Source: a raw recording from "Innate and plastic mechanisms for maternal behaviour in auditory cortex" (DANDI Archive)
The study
The authors image calcium in excitatory or inhibitory neurons of the auditory cortex of female mice while playing tones, pup distress calls and altered calls, and ask how much sensitivity to pup calls is innate and how experience with pups and oxytocin shape it.

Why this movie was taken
It is one of many recordings, made to compare cortical responses before and during co-housing with a mother and litter; it was not chosen for what it shows and may be uneventful. Mouse NV33 (C57BL/6) is a pup-naive virgin female at baseline. Two-photon imaging in vivo of a calcium indicator (type not given) in inhibitory neurons; a cell brightens as calcium rises with firing. Pitch-shifted versions of a pup call were played (the session name suggests call j8a), but sound times are not stored. One grey panel, 230 frames, about 0.26 s apart, 0 to 58.62 s, an excerpt (raw frames 265-498 of 980). Each frame is a running mean of 5 frames (1.3 s), lightly smoothed, so fast changes are blurred. Fine flicker is photon noise. No correction for motion or bleaching; fixed contrast; scale not recorded; the picture may be rotated or mirrored.

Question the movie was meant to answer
Does the brightness of individual inhibitory neurons change during the recording, and if so, in which cells, when and for how long?

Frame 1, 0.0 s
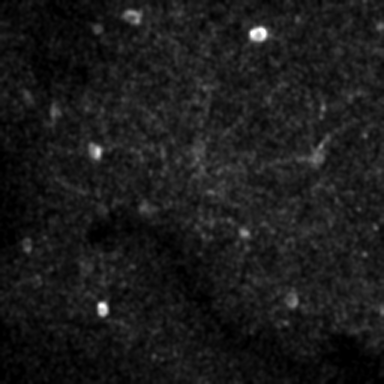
These are the inhibitory neurons of a pup-naive virgin's auditory cortex, scattered thinly among excitatory cells that carry no indicator and so stay unseen. In cortex generally, GABAergic cells make up roughly a fifth or less of neurons. They are driven by thalamic and local excitatory input and shape how strongly, when and how selectively their neighbours answer a sound. Spikes open voltage-gated calcium channels, so the indicator brightens quickly and fades over a second or so as calcium is cleared. Pitch-shifted pup calls probe how tightly these cells are tuned to a natural call before the female has experience with pups.

About a dozen somata can be picked out. Two are very bright, and one of these has a darker centre, as expected when indicator fills the cytoplasm but is excluded from the nucleus. Most others are faint. One dim neuron, enlarged here, shows its soma and two dendrites, one running obliquely and one sideways, so its processes lie partly in the focal plane. The dim mesh between cells is probably neuropil, and the dark oblique band probably the shadow of a blood vessel.

A single frame cannot separate firing from high indicator expression, depth or poor health; only changes within each cell will.

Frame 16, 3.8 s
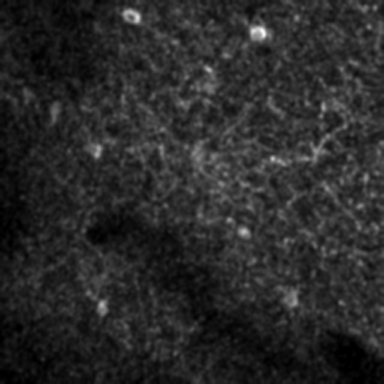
The inhibitory network's fine processes brighten together late in this interval, probably as calcium rises in many dendrites and axons at once. Between 3.1 and 3.8 s the neuropil becomes a brighter mesh, strongest around the neuron with two visible dendrites, whose sideways dendrite now carries bright spots. A shared volley of synaptic input, evoked by sound or by arousal or movement, could do this, but with no sound times the cause is open.

The somata do not join in as a group, with one exception. A second, dimmer dark-nucleus neuron, farther from the two-dendrite cell than the bright one, brightens by about 70% above its surroundings between 2.3 and 3.8 s while its ring keeps its shape, which fits calcium entering the cell body. The two bright cells in the lower and middle left instead dim by 40 to 50%, and several faint cells have disappeared. The two-dendrite neuron's soma had already faded by 2 s while its dendrites sharpened, which points to slow tissue movement through the focal plane rather than falling activity. An abrupt further shift could also explain part of the mesh. So, contrary to my first note, changes within a cell alone cannot prove firing here.

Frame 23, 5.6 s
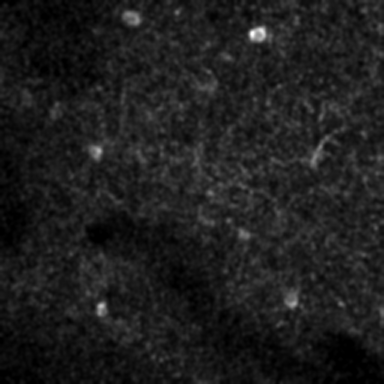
The surge in the inhibitory neurons' processes peaks near 4.4 s and dies away, probably a brief shared calcium rise with tissue movement added. The whole field reaches almost twice its usual brightness, on both sides of the vessel shadow, and is nearly back by 5.6 s. Through a 1.3 s average, that leaves an underlying event of about a second or less. A small shift in depth should change which processes are seen more than how bright they are on average. In another field of this mouse the mesh brightens with the somata in place, and there and in two other mice mesh peaks fall on a 10.2 s cycle at the same phase as this one. A timed sound is therefore the likeliest trigger, acting directly or through the small movements that sounds evoke (PMC9905016).

Movement does contribute, because thin processes absent at 3.8 s appear together at 4.1 s, and the bright dark-nucleus and lower-left somata dim and then start to recover. The two-dendrite neuron's sideways dendrite loses its bright spots while its oblique one persists, so the spots cannot be assigned to local calcium. The farther dark-nucleus cell rises and falls with the mesh, its ring in place, and is the one soma with a plausible response.

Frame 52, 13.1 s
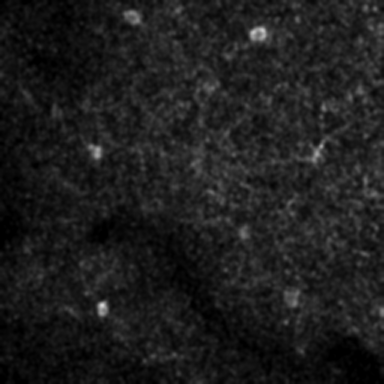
The inhibitory neuron below the vessel shadow now gives the clearest change in any single cell so far, probably a calcium rise, though movement may add to it. Its soma jumps in brightness between 5.6 and 6.9 s, stays high to about 9 s, then declines to 13.1 s. One brief burst would fade sooner, so this suggests sustained or repeated firing, perhaps to successive calls. The bright neuron with a dark nucleus brightens over a similar period and the middle-left cell more weakly, while the small cell across the vessel shadow barely changes. Such selectivity would fit individual tuning better than a network-wide volley.

Tissue depth shifts too, however. A faint soma with a sideways process emerges above the vessel shadow by 8.2 s, is clearest at 9.2 s and is almost gone by 10.5 s, while the two-dendrite neuron's soma fills out and then thins again. These look more like structures crossing the focal plane. The lower-left cell's rise precedes most of this, which favours activity without proving it.

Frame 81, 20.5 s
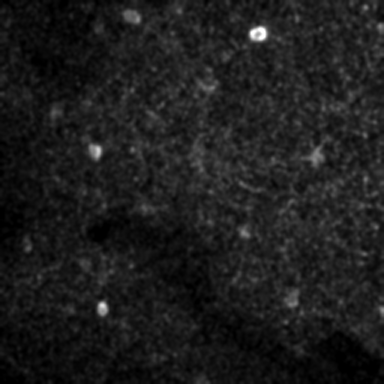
The bright inhibitory neuron with the dark nucleus brightens twice, briefly near 14.3 s and again by 19.2 to 20.5 s. Calcium rises during firing could do this, but depth shifts are at least as likely. The middle-left cell brightens at the same two times. Both are dimmer at 13.1, 15.6 and 17.9 s, when the two-dendrite neuron's processes are sharpest; at 14.3 and 20.5 s those dendrites thin out and its soma broadens. One slow movement of tissue through the focal plane would link all three cells, although arousal could add real activity. The same link weakens my earlier reading of the joint rise from 6.9 to 9 s as selective tuning. The mesh stays flat near 14 to 15 s, one 10.2 s cycle after the first surge, so whatever sets that cycle does not recruit the network every time.

The small soma beside the vessel shadow doubles in brightness from 14.3 to 15.6 s and fades again by about 17 s, out of step with those cells. A beaded process, probably an axon or a smooth, varicose dendrite, appears near the two-dendrite neuron at the same 15.6 s, is weaker at 16.9 s, and by 17.9 s a smoother curved length shows in that area. Soma and neurite together are probably being cut at a new depth, so no cell shows a clearly independent response.

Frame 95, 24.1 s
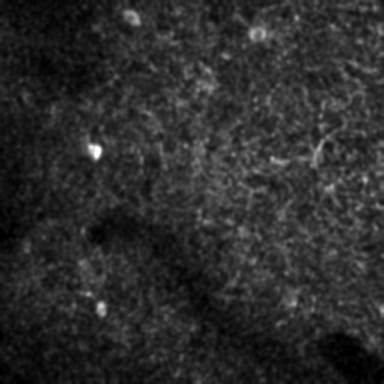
A second surge spreads through the inhibitory neurons' processes, probably combining movement of the tissue with a real calcium rise. The mesh is faint until 22.3 s, emerges by 22.8 s and is still bright at 24.1 s on both sides of the vessel shadow. The two-dendrite neuron's soma gives way to a sharp oblique dendrite, and bright spots return on its sideways one, much as in the first surge, so a similar depth has probably been revisited. The broad haze could also reflect shared input, perhaps linked to sound, movement or arousal.

The middle-left neuron brightens strongly from 22.8 to 24.1 s, while the dark-nucleus cell keeps dimming and the lower-left cell weakens. The middle-left cell thus breaks the pairing I described at 20.5 s and is a candidate for its own response, though a changed outline leaves depth possible. The dark-nucleus cell is fading by 21.8 s, before the clearest shift, so calcium clearance may contribute.

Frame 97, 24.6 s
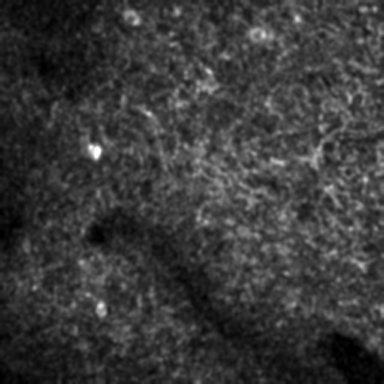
The surge in the inhibitory neurons' processes is still growing, probably through a widespread calcium rise in dendrites and axons together with another shift in depth. The mesh strengthens modestly by 24.3 s and jumps by 24.6 s on both sides of the vessel shadow, the whole field gaining about a third in half a second. Because each frame averages five, so quick a step implies an abrupt underlying change. It comes two 10.2 s cycles after the same stage of the first surge, so a regularly timed sound is a likely trigger, with arousal or movement as a possible link.

The other somata and thicker dendrites mostly do not follow. The middle-left neuron stays bright but gains nothing, the lower-left one barely changes, and the two-dendrite neuron's oblique dendrite fades while its base by the soma stays visible. In the two neurons with dark nuclei farthest from the vessel shadow, the cytoplasmic rims become patchier, though both brighten slightly. Meanwhile a curved process between the middle-left and two-dendrite neurons sharpens. This mixture shows that the tissue is moving, but movement alone does not readily explain a gain spread over the whole field, so real neuropil activity is probably superimposed. No soma shows a clear new response.

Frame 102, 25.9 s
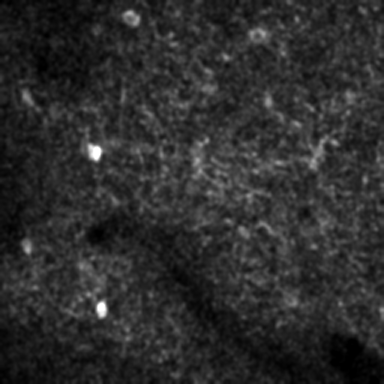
The surge in the inhibitory neurons' processes peaks and ends, most likely as dendritic and axonal calcium falls while the tissue shifts to another depth. The mesh keeps climbing to 25.1 s, when the field is about 2.4 times its usual brightness, then fades steeply on both sides of the vessel shadow to 25.9 s. That peak comes 20.7 s after the first one, twice the 10.2 s cycle seen in other recordings. The slow build-up from about 22.8 s makes this surge longer than the first, but its tall part is equally short, so one brief volley of input could supply it.

The lower-left neuron is dimmest near 25.1 s, then nearly doubles by 25.9 s. It also rose just after the first surge, which suggests either delayed firing once that episode ends or its soma re-entering focus. Refocusing is favoured because two faint somata emerge at the far left by 25.6 s, one with a short process, while the two-dendrite neuron loses its long oblique dendrite and a new curved neurite appears near the vessel shadow. This weakens my 13.1 s case for a calcium rise in the lower-left cell. The middle-left neuron dips by about a fifth near 25.1 s and recovers alongside it, so neither shows a clearly independent response.

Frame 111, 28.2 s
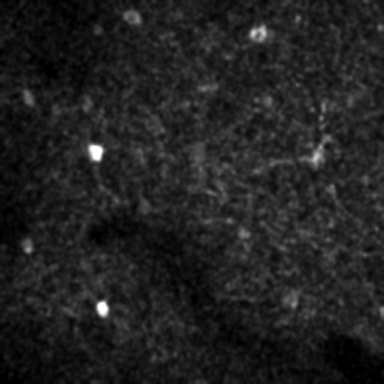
The middle-left and lower-left inhibitory neurons reach their brightest as the processes settle back towards baseline, probably because refocusing and possibly some lasting calcium rise add together. The lower-left soma peaks near 27.1 s and the middle-left one near 27.6 s, both bright enough to clip. Two far-left somata brighten with them and are strongest near 26.5 s. The middle-left neuron also broadens and gains a visible descending neurite, so depth explains at least part of its gain. The two-dendrite neuron agrees: its soma fills in and its oblique dendrite sharpens by about 27.1 s. The oblique dendrite then shortens while the sideways one becomes a continuous line by 28.2 s, as expected if different depths of one arbor are being cut in turn. A row of beads above it, an axon or varicose dendrite, appears by 27.1 s and persists.

The dark-nucleus neuron nearer the two-dendrite cell brightens by about half, mainly from 27.4 to 28.2 s, after those cells have peaked, while the other dark-nucleus cell has faded. This happens with the two-dendrite neuron's processes still visible, which weakens the simple opposition I drew at 20.5 s. A calcium rise is plausible, but uneven or tilted tissue movement could do the same.

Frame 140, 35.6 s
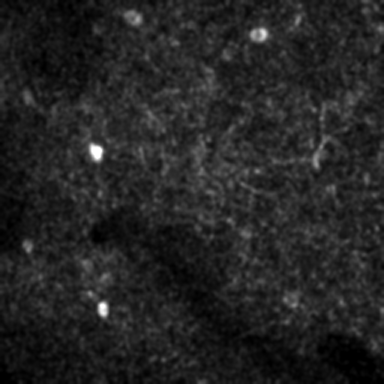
The middle-left inhibitory neuron and the dark-nucleus neuron nearer the two-dendrite cell change in opposite directions, which separate activity could explain. The middle-left cell dims by 29.4 s, partly recovers by 30.5 s, is dimmest near 33.0 s, and then more than doubles from 34.3 to 35.6 s, its soma staying in place. The dark-nucleus cell is low near 29.9 s, doubles to a peak near 33.5 s, then loses about 40% by 35.3 s. Differently timed firing could produce this, but so could tilted tissue cutting each soma at a different depth.

Depth is clearly still drifting: far-left and other faint somata come into view near 31.7 s and fade again, and the two-dendrite neuron's soma thins by 35.1 s while its dendrites remain. The beads above it join into a nearly continuous process reaching that dendrite, so they are probably a branch of the same cell rather than a separate axon.

The neuropil mesh rises by about a third to a small peak near 35.1 s and is already fading at 35.6 s. This is one 10.2 s cycle after the second surge, so the same timed sound has probably recruited the network again, more weakly. The middle-left cell's steep rise falls at the same moment and is a candidate response, though with movement it is not proof.

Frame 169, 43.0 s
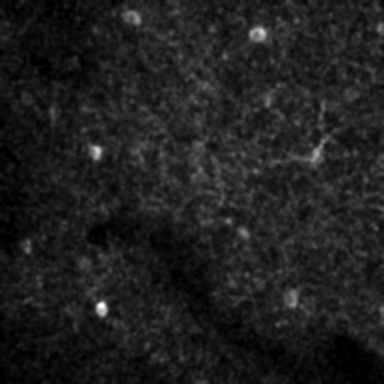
The inhibitory network's processes brighten in another surge, separate from the small one near 35.1 s, probably through tissue movement with a real calcium rise superimposed. The mesh first falls to baseline by about 36.4 s, climbs from 36.9 s to about 1.5 times its usual level at 37.9 s on both sides of the vessel shadow, and is gone by 39.4 s. Unlike the earlier surges it falls off the 10.2 s cycle, so a spontaneous twitch or arousal is likelier than a timed sound; in other mice, closely similar twitches occur with and without sound (PMC13326863). Bright segments return on the two-dendrite neuron's sideways dendrite, while the dark-nucleus cell nearest it almost vanishes and then reappears as a clear ring by 39.4 s. Losing its resting outline so briefly fits leaving focus better than reduced firing.

The middle-left cell loses more than half its brightness from 36.9 to 39.2 s, and it and the lower-left neuron are still dim at 39.4 s, after that ring has returned. They recover from 40.4 s, the middle-left cell only partly. Calcium clearance could contribute to their lag, but tilted movement could too. The dark-nucleus cell peaks again near 41.6 s and fades by 43.0 s, a possible brief response. The lower-left cell begins a further rise at 42.7 s, as faint far-left and central somata start to emerge, which favours refocusing.

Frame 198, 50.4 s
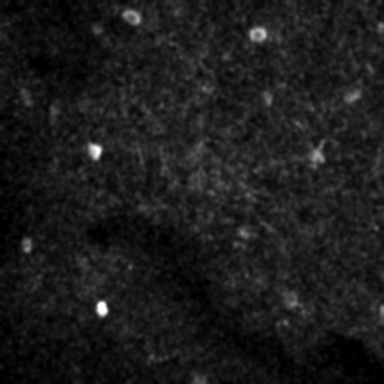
The inhibitory network stays quiet, with no new surge in its processes, although the 10.2 s cycle passes again near 45 s. The tissue instead settles quickly at a depth that cuts more cell bodies. The lower-left neuron brightens by half between 43.0 and 43.8 s while a far-left soma and the faint soma above the two-dendrite cell gain brightness in the same second, and the fine processes around them change pattern. So many structures changing together fits a shift in depth better than a response in the lower-left cell, which then stays bright.

The two-dendrite neuron's soma fills out by 44.3 s, its curved oblique dendrite stays visible through 49.1 s, then by 50.4 s only a stub remains, and its sideways dendrite and ascending beads have faded. Falling calcium should not empty the dendrites while the soma stays full, so refocusing is likelier. The far-left somata and the dark-nucleus cell farther from it also sharpen near 50 s.

The middle-left neuron completes the recovery it had only begun by 43.0 s, brightening unevenly as its outline broadens. Sustained firing could add to this, but the change of shape favours depth. The nearer dark-nucleus cell rises slightly to about 46 s and sinks again, without repeating its brief peak near 41.6 s. No soma shows a convincing response.

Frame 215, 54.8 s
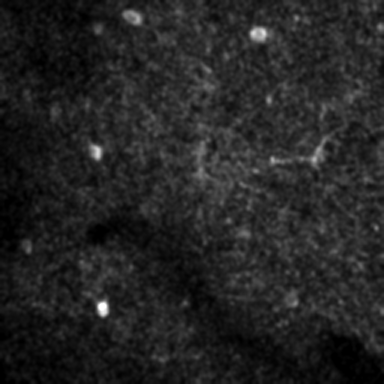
A fourth main surge in the inhibitory neurons' processes is probably starting, with the tissue again moving in depth and any shared calcium rise hard to separate from that. The shift starts gently. From about 52.0 s the two-dendrite neuron regains its oblique dendrite and ascending beads while its soma stays full. By 54.8 s the soma has thinned, the sideways dendrite is sharp and ends in a bright spot, and the mesh has strengthened slightly. The middle-left and far-left somata dim over the same last step, and the oval soma above nearly vanishes. The nearer dark-nucleus cell loses its dark centre, as expected if the plane now cuts cytoplasm above or below its nucleus, so its brighter centre is weak evidence of firing.

The middle-left cell brightens by about half from 51.7 to 53.0 s before dimming, and the lower-left cell by about a third from 51.5 to 53.8 s. Their joint rise could be firing, but it follows the two-dendrite neuron's refocusing too closely to say. A faint, branched patch between the middle-left and two-dendrite neurons, perhaps a soma or converging dendrites, also brightens from about 51 to 53 s, then thins to a strand. Drifting focus would explain all three.

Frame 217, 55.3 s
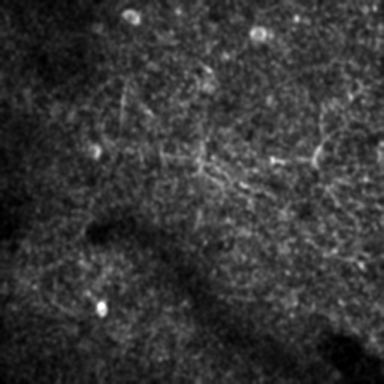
The surge in the inhibitory neurons' processes is now under way, most likely a shared calcium rise accompanied by a shift to a depth that shows more dendrites and axons. The mesh climbs through both steps on both sides of the vessel shadow and roughly doubles the field's usual brightness. Within a five-frame average, that gain implies an abrupt underlying change, and it comes three 10.2 s cycles after the same stage of the second surge, as a timed sound would produce. Long, thin neurites emerge together beside the middle-left neuron and below the two-dendrite cell, while the middle-left soma shrinks to a dim crescent and the faint far-left somata nearly vanish. A calcium rise could light up processes, but it would not thin cell bodies, so movement is present too.

The farther dark-nucleus cell brightens as the mesh climbs, its ring still in place, and this resembles its rise in the first surge. The branched patch now joins several neurites, including two running toward the two-dendrite cell, so it is more likely converging processes than a soma, and its brightening at 53.2 s is weaker evidence of local firing. The nearer dark-nucleus cell dims and regains its dark centre, again fitting refocusing. The lower-left soma dims only slightly.

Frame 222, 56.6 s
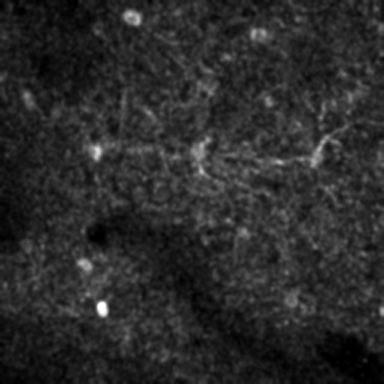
The surge in the inhibitory neurons' processes peaks and ends, most likely as a brief calcium rise is cleared and the tissue returns to a depth that cuts more cell bodies. The mesh is strongest near 55.5 to 55.8 s, about 2.4 times the usual level, and falls steeply on both sides of the vessel shadow by 56.6 s. A small soma between the lower-left neuron and the vessel shadow begins to emerge by 55.8 s, while the mesh is still bright, and a far-left soma follows from 56.3 s. The middle-left soma also partly refills. Falling calcium alone would not bring several somata into view.

The farther dark-nucleus cell is brightest near 56 s, about 40% above its level at 54.8 s, and starts to fall by 56.6 s, much as it did in the first surge. Repeating with the mesh makes it the best candidate for a somatic response, though its centre fills in, so depth may contribute. The branched patch fills out into a compact body with tapering neurites as its long branches fade, so it is probably a soma after all, contrary to my last note. The two-dendrite neuron's oblique dendrite thickens at its base and its sideways dendrite lengthens toward that body. The nearer dark-nucleus cell stays dim and patchy.

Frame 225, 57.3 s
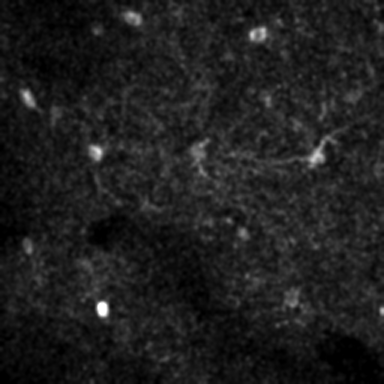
The inhibitory neurons' processes settle after the surge, most likely because any shared calcium signal clears while the tissue keeps returning to its earlier depth. The mesh fades at each step on both sides of the vessel shadow. The middle-left soma refills slightly and regains its descending neurite, two far-left somata sharpen, one of them doubling in brightness, and the two-dendrite neuron's soma fills out as its sideways dendrite loses its bright spot. The small soma near the lower-left neuron, which began to emerge by 55.8 s, is almost gone by 57.3 s. Fading calcium could dim it, but a cell crossing the focal plane during the return explains its brief visit better.

The nearer dark-nucleus cell becomes a bright ring while the farther one dims by about a quarter and partly loses its dark centre. Tilted movement could produce this, but the farther cell's fall also follows the mesh, as clearing calcium would. The nearer cell recovered its ring after the previous surge too, so rebound firing is possible but refocusing likelier. The branched body dims but keeps its tapering neurites, consistent with a soma. The lower-left cell gains a little more brightness, ending the dip it made during the surge, though it is bright enough to clip.

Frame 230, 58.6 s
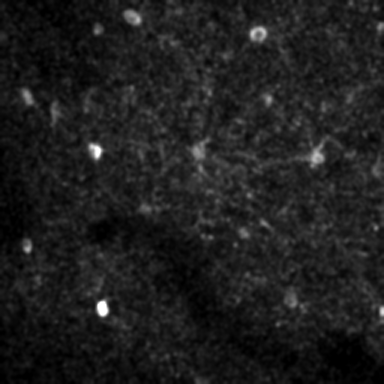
The inhibitory neurons end the excerpt still refocusing after the last surge, with no new network-wide rise. The two-dendrite cell's sideways dendrite fades and its oblique dendrite thins to a short arc, while its soma becomes rounder with a slightly darker middle. Both dark-nucleus cells gain smoother rims around clearer nuclei, probably because the plane now cuts nearer their middles. A short neurite also appears on the two-dendrite cell's side of the vessel shadow by 58.1 s.

The middle-left soma brightens to 58.6 s as its descending neurite disappears. Firing could contribute, but lost neurite with fuller soma again favours depth. The branched body keeps its tapering neurites, supporting a soma, and the lower-left cell stays steady, though saturation could hide a change.

Across the excerpt, mesh peaks near 4.4, 25.1, 35.1 and 55.8 s sit on a 10.2 s cycle shared with other recordings, so the network probably answers a timed sound, directly or through movement; the peak near 37.9 s does not fit. The farther dark-nucleus cell brightens most clearly in the first and last of these and is the best candidate for a somatic response. The middle-left and nearer dark-nucleus cells may also be active, but without motion correction or sound times no cell shows a proven response or call tuning.

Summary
Inhibitory neurons set how strongly and selectively auditory cortex answers sound, and their indicator brightens as spikes or synaptic input let calcium in. Here about a dozen sparse somata, with a mesh of dendrites and axons, changed repeatedly over 58.6 s. The mesh peaked five times: near 4.4, 25.1 and 55.8 s, when the field was 1.8 to 2.4 times its usual brightness, and more weakly near 35.1 and 37.9 s. All but the last fall on a 10.2 s cycle, at the same phase as in other recordings from this mouse and two others. A timed sound is therefore the likeliest trigger, either driving the cortex or evoking small body movements and arousal, as sounds do in other mice (PMC9905016). Two cycles, near 15 and 45 s, brought no surge. During surges several somata thinned or dimmed while new processes appeared, so the tissue also moved in depth, but a doubling over the whole field is hard to explain without calcium. Between surges the tissue drifted, with a quick shift near 43 s.

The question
Partly. Individual brightness clearly changes, but firing is not proven. The farther dark-nucleus cell rises about 70% near 4 s and 40% near 56 s, each for about 2 s and with the mesh, and only weakly near 25 s; it is the best candidate for a somatic response. The middle-left neuron rises from 22.8 s to its peak near 27.6 s, is lowest near 33.0 s, more than doubles by 35.6 s, falls by 39 s and again at 55.5 s. The nearer dark-nucleus cell peaks near 1, 8, 14.3, 20, 33.5 and 41.6 s and dims in most surges. The lower-left cell rises at 5.4-7 s, 25.3-27 s and 42.7-43.8 s and stays high for seconds, clipped at its brightest. Shape changes and drift accompany many of these changes. Without sound times, call tuning cannot be judged.

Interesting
The surges keep to a cycle but skip some turns and vary in size. Different pitch versions could recruit the network differently, or arousal could gate it. I am fairly confident of the timing, but not of whether sound acts directly or through movement; in other mice near-identical twitches occur with and without sound (PMC13326863). Logged sounds, whisker and pupil video, and a calcium-independent second fluorophore would separate these.

The middle-left and nearer dark-nucleus neurons diverge from 29.4 to 35.6 s, which could reflect different tuning or different inhibitory classes. Confidence is low, because tilted movement could mimic it. Fast volumetric imaging with logged call times, followed by staining for parvalbumin, somatostatin and VIP, would test it.

The lower-left soma stays compact and bright without a visible dark nucleus, unlike the ringed cells. Indicator may have entered its nucleus, which in other work accompanies prolonged expression and abnormal responses (PMC9699699), or saturation and depth may hide the nucleus. Confidence is low. Imaging at lower gain through its full depth and measuring its decay after evoked spikes would tell.

